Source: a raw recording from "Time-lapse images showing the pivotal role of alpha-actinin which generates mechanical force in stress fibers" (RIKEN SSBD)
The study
The authors reduce the actin crosslinker alpha-actinin in mouse C2C12 myoblasts with an shRNA targeting all four isoforms, and compare these cells with cells expressing a non-targeting shRNA. The collection holds confocal movies of stress fibers, FRAP of GFP-actin, and 4-hour migration movies on glass or 2.3 kPa polyacrylamide gel.

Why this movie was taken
It is one of several recordings in a single-cell migration assay, here knockdown cells on glass. Cells were seeded sparsely on fibronectin-coated glass and grown overnight. Single panel, grey phase contrast (Nikon BioStation IM, 37 C, 5% CO2), with no fluorescence, so neither alpha-actinin level nor stress fiber proteins are reported. 25 frames, 10 min apart, 0 to 240 min; 0.441 µm per pixel, field 353 x 265 µm. No stimulus or drug is recorded. Of 7 focal planes 2 µm apart, the sharpest overall is shown throughout. Contrast is fixed, so bright halos can clip; drift and background are uncorrected. Whole-field brightness changes are probably instrumental, and stationary blurred rings or shading probably out-of-focus material or optics (both inferred). Events shorter than 10 min can be missed.

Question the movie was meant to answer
How do the shape, protrusions and position of sparse alpha-actinin knockdown cells on glass behave over 4 hours?

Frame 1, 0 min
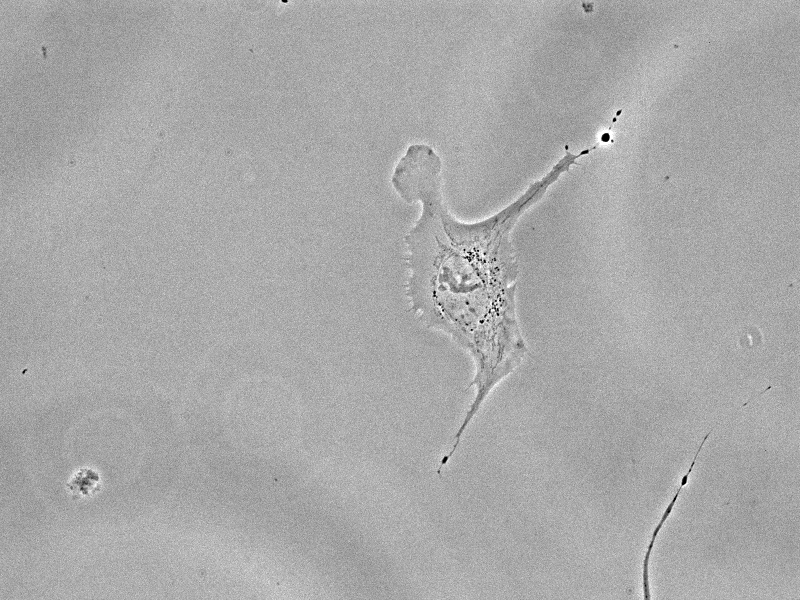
A C2C12 myoblast crawls by pushing out actin-driven lamellipodia, gripping fibronectin through integrin adhesions, and pulling its body and rear forward with myosin tension. Alpha-actinin normally crosslinks actin in stress fibers and helps couple it to adhesions. With it knocked down, the movie asks whether the cell can still keep a front, move its body and release its tails on stiff glass; phase contrast shows neither the knockdown nor the fibers themselves.

At the start, the central cell is well spread and multipolar, with no single dominant axis. One arm ends in a broad, thin fan, probably an active lamellipodium, connected to the body by a narrower neck. A second, long arm tapers into beaded strands, and the opposite end narrows to a thin tail; both look like retracting or poorly released ends, though one image cannot give direction. Smooth concave edges between the arms suggest that the cortex is under tension between anchored points, so some contractility probably remains. Short spikes along one flank may be small protrusions or retraction fibers. Dark granules, probably lysosomes or lipid droplets, and threadlike organelles, probably mitochondria, surround a nucleus with prominent nucleoli. A neighbour extends only a slender, beaded process into the field, too far away for contact.

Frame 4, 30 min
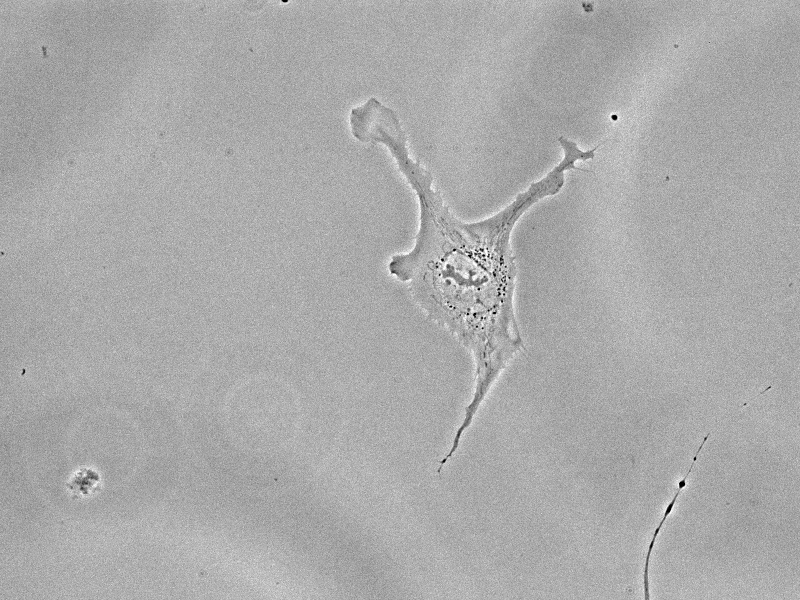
The cell is building fronts faster than it can move its body. The fan advances roughly 28 µm in 30 min, fairly steadily at about 1 µm/min, so it is confirmed as an active lamellipodium, probably driven by Arp2/3 actin assembly. Its neck draws out into a long arm with threadlike organelles running along it, while the nucleus barely shifts and the opposite tail tip stays in place. The cell is therefore lengthening rather than translocating.

The beaded arm, which I read as a probable retracting end, instead re-spreads a small fan at its tip by 10 min and bulges along its side by 30 min. The largest bead on its strand is gone by 10 min, and a single bead remains beyond the tip, perhaps on a thin thread. A new knob appears on the flank by 20 min and widens into a small lamella, with a smooth concave edge under probable tension between it and the main arm.

Competing fronts and a held tail could reflect weak polarity or poor force transmission, but neither needs the knockdown: non-targeting cells in the same assay are also multipolar.

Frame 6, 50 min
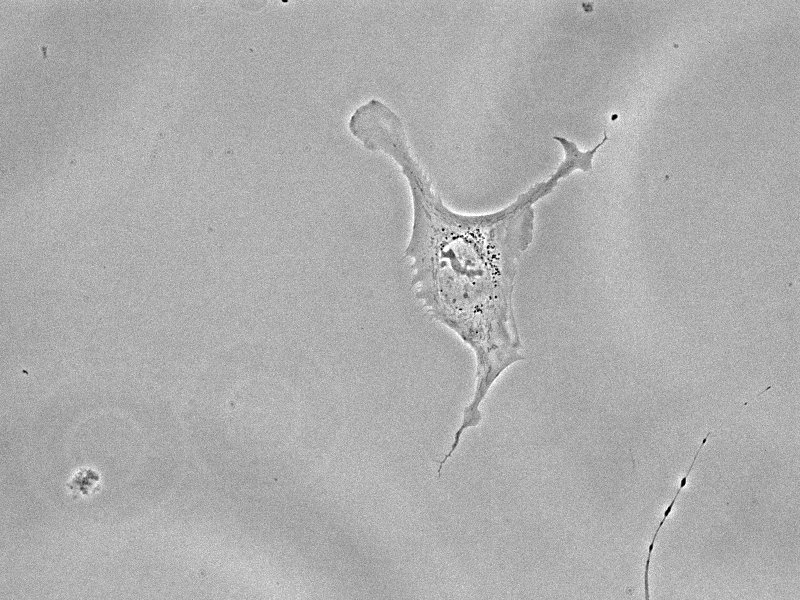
The cell keeps starting new fronts, but few of them last. The main fan's steady advance is interrupted: by 40 min its tip pushes roughly 10 µm farther out while pinching off behind, and a second lamella swells along the arm. By 50 min the tip has fallen back and a single rounded fan has re-formed near its 30 min position, perhaps because the second lamella merged into it. In neurons, a growth cone likewise draws back to meet an oncoming actin wave and then merges with it [PMC5741660]; alternatively, the new extension was too weakly anchored to hold.

The flank lamella collapses by 40 min, leaving a spiky edge, probably of retraction fibers and small ruffles. Meanwhile a new lamella grows from the opposite flank, at the base of the other arm, and the tail gains a small side bulge.

The edge between the two arms becomes a broad smooth arc lined by a dense band, possibly a contractile actin bundle. The nucleus shifts only about 4–5 µm toward it, while the tail tip stays anchored. So the cell can still carry tension, but opposed anchors probably hold its body nearly in place.

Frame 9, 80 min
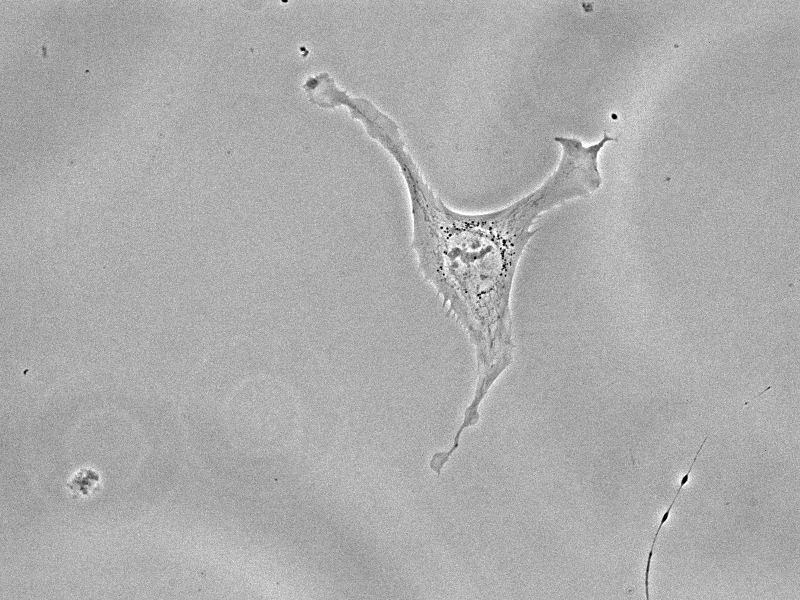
The cell resumes building fronts on both upper arms, and its body begins to follow. The main fan's tip gains roughly 25 µm in 30 min. By 80 min the fan is smaller and darkened at its edge, perhaps by a ruffle or attached debris, while a second lamella swells along the arm behind it, as at 40 min.

The lamella at the base of the other arm does not collapse in place. It travels outward along the arm at about 1 µm/min and merges with the tip fan by 80 min, leaving a broad arm and short spikes, probably retraction fibers. This suggests a self-propagating actin wave with adhesions assembling ahead and letting go behind; similar growth cone-like waves run along neuronal processes, at about 2 µm/min [PMC5741660].

The anchored tail also re-spreads a small fan by 80 min rather than releasing. The nucleus turns, as its nucleoli show, and advances about 8 µm toward the arc between the two arms, mostly after 60 min. Tension along those two arms could draw it there, while the held tail probably limits the cell as a whole.

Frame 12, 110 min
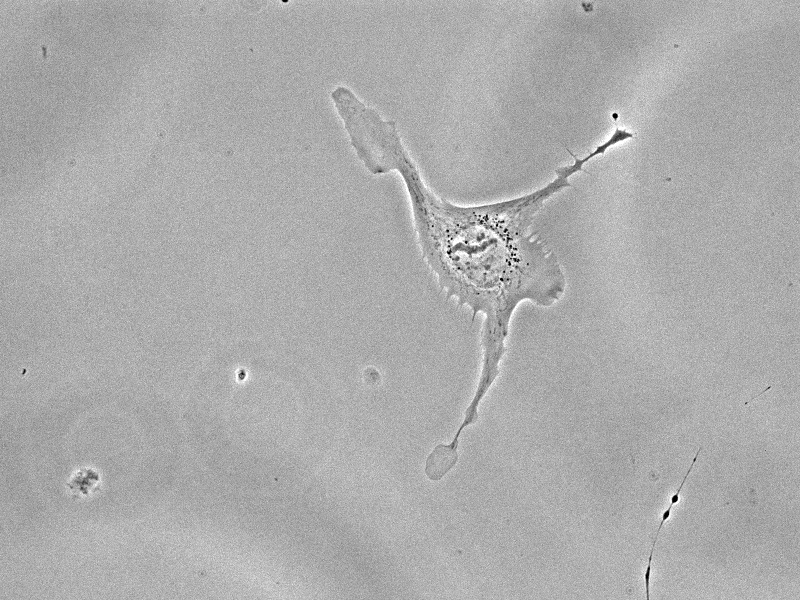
The cell redistributes its protrusive activity again and draws in its rear, while the nucleus moves only a few µm. A new lamella, absent at 90 min, bursts from the flank between the beaded arm and the tail. It reaches roughly 20 µm by 110 min, with a ruffled edge early on and spikes, probably retraction fibers, where its upper side withdraws. Over the same 20 min the broad rear of the body narrows from about 21 to 9 µm across and becomes a long tail arm, while the tail fan enlarges at its anchored tip. Rear contraction and the new front may be linked by displaced cytoplasm and membrane, though the timing alone cannot prove it.

Meanwhile the beaded arm's fan collapses and the arm thins to a strand, yet its tip stays attached and ends about 7 µm farther out. The arm therefore loses its lamella but not its anchor.

On the main arm, the trailing lamella merges into the tip fan by 90 min; another swells by 100 min and fuses by 110 min. This repetition strengthens the wave idea. The tip falls back about 13 µm as the second one fuses, as neuronal growth cones do when a wave arrives [PMC5741660], so the waves do not ensure net advance.

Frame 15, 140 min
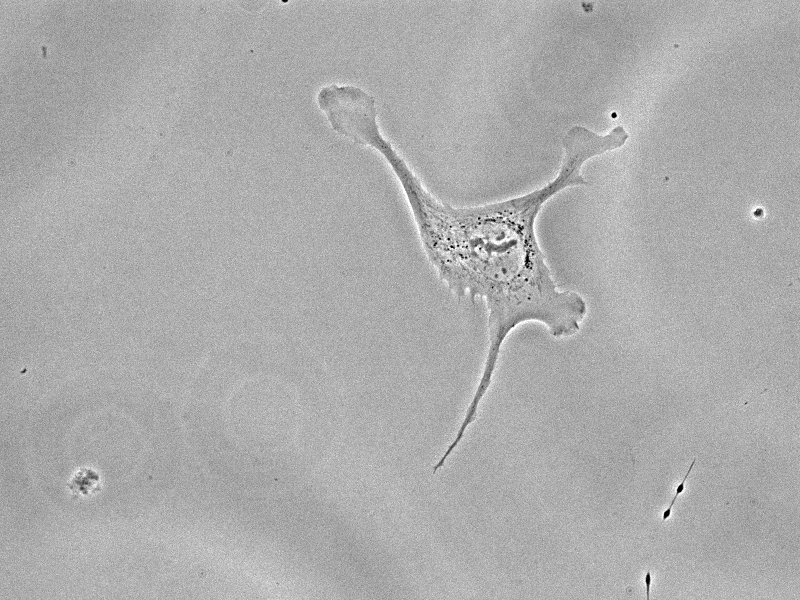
The cell body takes another step, comparable to its advance by 80 min but now sideways: the nucleus moves only about 3 µm from 110 to 130 min, then about 6–7 µm by 140 min toward the side bearing the flank lamella. Many granules are left behind it, so it probably moves partly relative to the cytoplasm. The flank lamella persists and advances roughly 10 µm, with a ruffled edge. Smooth concave edges form on both sides of it, suggesting tension between its adhesions and the two neighbouring arms.

Meanwhile, a lamella swelling along the beaded arm at 120 min travels outward and re-spreads the tip, confirming that the anchor had survived. On the main arm, the tip fan collapses to a spiky remnant at 130 min as another lamella swells behind it, then a broad fan re-forms by 140 min. Waves may thus renew failing fronts. The tail loses its fan and thins, but its tip barely retreats.

The neighbour's process appears to break between 120 and 130 min, leaving a beaded fragment, though a very fine thread could remain.

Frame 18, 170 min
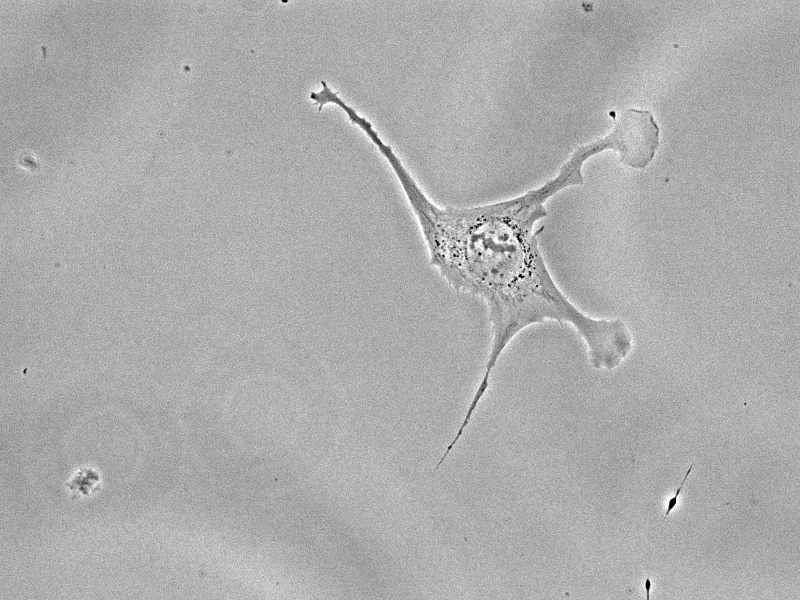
The cell now shifts protrusion away from its main arm, so that two fronts on the opposite side dominate. The flank lamella advances about 26 µm, near 1 µm/min, and draws out a new arm behind it; threadlike organelles, probably mitochondria, extend into its base. The beaded arm's lamella gathers into one broad fan and gains roughly 14 µm.

On the main arm, the tip fan shrinks by 150 min while another lamella swells behind it. This time no fan re-forms: by 170 min the arm is thin and dark with a spiky tip, so a wave does not always renew a failing front. The tip still holds its position, and the tail thins and beads without releasing.

Despite this bias in protrusion, the nucleus stays nearly still, so the step at 140 min has not begun sustained translocation. The held ends probably resist the pull of the new fronts. Small ruffles appear on the edge between those fronts at 170 min, so initiation remains dispersed.

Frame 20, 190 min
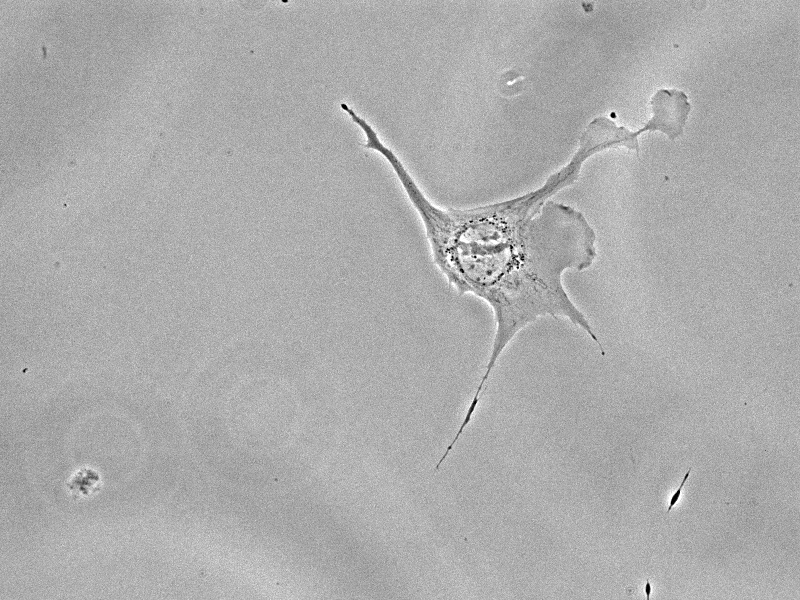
The cell swaps its fronts again, and one of its ends finally begins to come in. The small ruffles noted on the edge between the two fronts become a lamella by 180 min and advance about 25 µm by 190 min, with the edge still dark and probably ruffling. At the same time the flank arm's fan collapses within 10 min and leaves a thin, retracting strand, so that front was not stable. The two fronts may compete for actin or membrane, although the timing alone cannot show it.

The main arm's tip, long held, now draws back about 15 µm, so adhesion there is giving way and contraction can still retract an arm after knockdown. The beaded arm's fan gains roughly 17 µm but becomes narrowly tethered, with another lamella swelling behind it. The tail tip stays anchored.

The nucleus moves about 6 µm away from the new lamella, into the granule cluster, undoing much of its earlier step. Recoil after the flank arm weakened, or rearward actin flow, could explain this.

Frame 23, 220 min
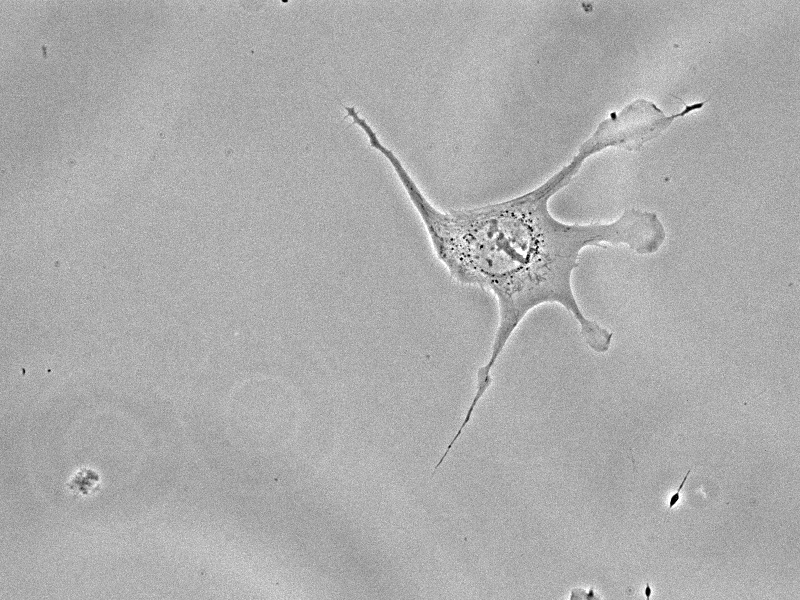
The cell keeps recycling the same few arms, but its body now follows a front. The new lamella advances about 30 µm, near 1 µm/min, and its sides pull in behind it, so it becomes a fan-tipped arm with smooth concave edges, probably under tension. Meanwhile the nucleus shifts toward this side over each interval, by about 8–11 µm in all, reversing its earlier recoil, and turns by roughly 50°. Several granules trail behind, so it again moves partly relative to the cytoplasm.

On the beaded arm, the trailing lamella merges into the tip fan by 200 min. The arm thins to a spiky strand by 210 min, and a fine thread ties it to a bead, consistent with a retraction fiber. By 220 min the tip fan has collapsed to a dense remnant while a fresh lamella swells behind it.

The flank arm re-spreads a small fan, so its anchor had not been lost. The main arm draws back about 7 µm more by 210 min, trailing a fine thread ahead of its tip, probably a retraction fiber, but by 220 min it has pushed out again by about 4 µm. Its retraction has therefore stopped rather than merely slowed. The tail swells locally but stays held, so release remains incomplete.

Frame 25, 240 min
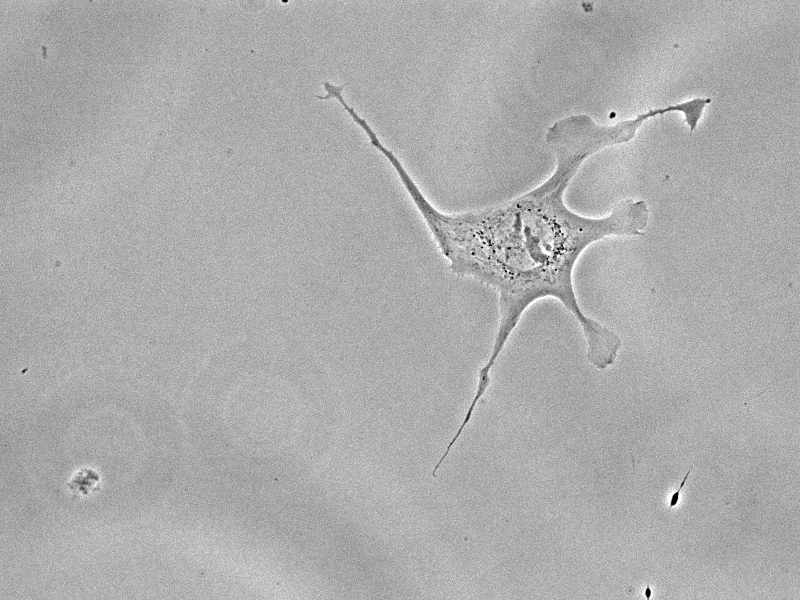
The cell continues moving its body toward the side bearing three of its arms: the nucleus advances about 11 µm in 20 min and the granules largely move with it, perhaps because contraction pulls against adhesions on that side. Yet the fronts there do not simply lead. The newest arm thins to a dark, spiky tip by 230 min, then draws back about 11 µm and widens by 240 min, so body and arm partly converge.

On the beaded arm, the fresh lamella reaches and re-spreads the tip by 230 min. The tip then shrinks to a small triangular fan on a thin strand, while another lamella grows large near the base, so the wave cycle repeats from an anchored tip. The flank fan enlarges, gaining about 7 µm.

The main arm goes on re-extending, by about 14 µm, which undoes most of its retraction; it probably follows the thin thread seen ahead of its tip at 200–210 min. The tail tip stays held. The cell therefore ends still multipolar, with intermittent body movement and incomplete release. Non-targeting cells in the same assay also end multipolar, some with long held tails, so these features alone cannot be ascribed to the knockdown.

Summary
A crawling myoblast must couple actin-driven protrusion, integrin adhesion, contraction and rear release. This knockdown cell protruded vigorously but coupled these steps intermittently. From 0 to 30 min its main lamellipodium advanced near 1 µm/min while the nucleus barely moved. Lamellae then repeatedly swelled along existing arms, travelled outward and re-spread their tips, probably as actin waves; some tips failed anyway, as on the main arm by 170 min. Between 90 and 110 min the rear of the body narrowed into a long tail arm as a flank front appeared and began to draw out a fourth arm; another, from 180 min, became a fifth. Concave edges between arms suggest that tension remained. The main arm retracted from 170 to 210 min, then re-extended through 240 min, while the tail tip stayed within a few µm throughout. The nucleus moved in steps, including ones by 80 and 140 min, recoiled by 190 min, then advanced through 240 min. Opposing adhesions probably limited translocation, but forces and adhesions were not measured.

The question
The movie answers this partly: it describes one cell clearly. The cell goes from three main processes (0 min) to five (240 min), with long arms, concave edges and changing fan-shaped fronts. Protrusions start at several sites and often collapse or renew (50, 140, 190 and 240 min). Position does change: the nucleus ends roughly 35–40 µm from its start, about 0.15 µm/min net, toward the side bearing three arms, while the tail tip stays held (0 versus 240 min). Migration is therefore intermittent, with incomplete release, but not clearly abnormal. In two non-targeting movies from the same assay, five cells followed for 4 h ended about 5 to 60 µm from their start, and they too were multipolar. Work elsewhere points both ways: sparse crosslinking is proposed to weaken adhesions and speed migration [PMC11347286], whereas loss of alpha-actinin-4 slows fibroblasts [PMC2978680]. One cell cannot settle this, and phase contrast does not report adhesions or stress fibers.

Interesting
1. Lamellae travel outward along arms and merge with tip fans (50–80, 120–140 and 190–230 min), and the main tip often shrinks or draws back as one approaches (50, 110 and 130 min). Neuronal actin waves do the same, and their pull on the tip needs myosin II [PMC5741660]. The movement is clear; the mechanism here is uncertain. Image F-actin, Arp2/3 and paxillin every few seconds, with Arp2/3 or myosin II inhibition.

2. The nucleus turns and moves partly independently of nearby granules, with its elongated nucleolus reoriented by roughly 60–70° between 190 and 240 min. Microtubule motors or perinuclear actin could cause this. I am fairly confident of the turning, though tilt could contribute. Label nucleus and centrosome, then inhibit dynein or disrupt LINC complexes, which connect nucleus to cytoskeleton.

3. The neighbour's thin process beads and apparently breaks between 120 and 130 min; the fragment has two swellings at 140 min but one main swelling by 150 min. Membrane tension could drive pearling, breakage and coalescence. The change is clear, but a very thin connecting thread could remain. Membrane dye with fast imaging, plus photobleaching for continuity, would test this.

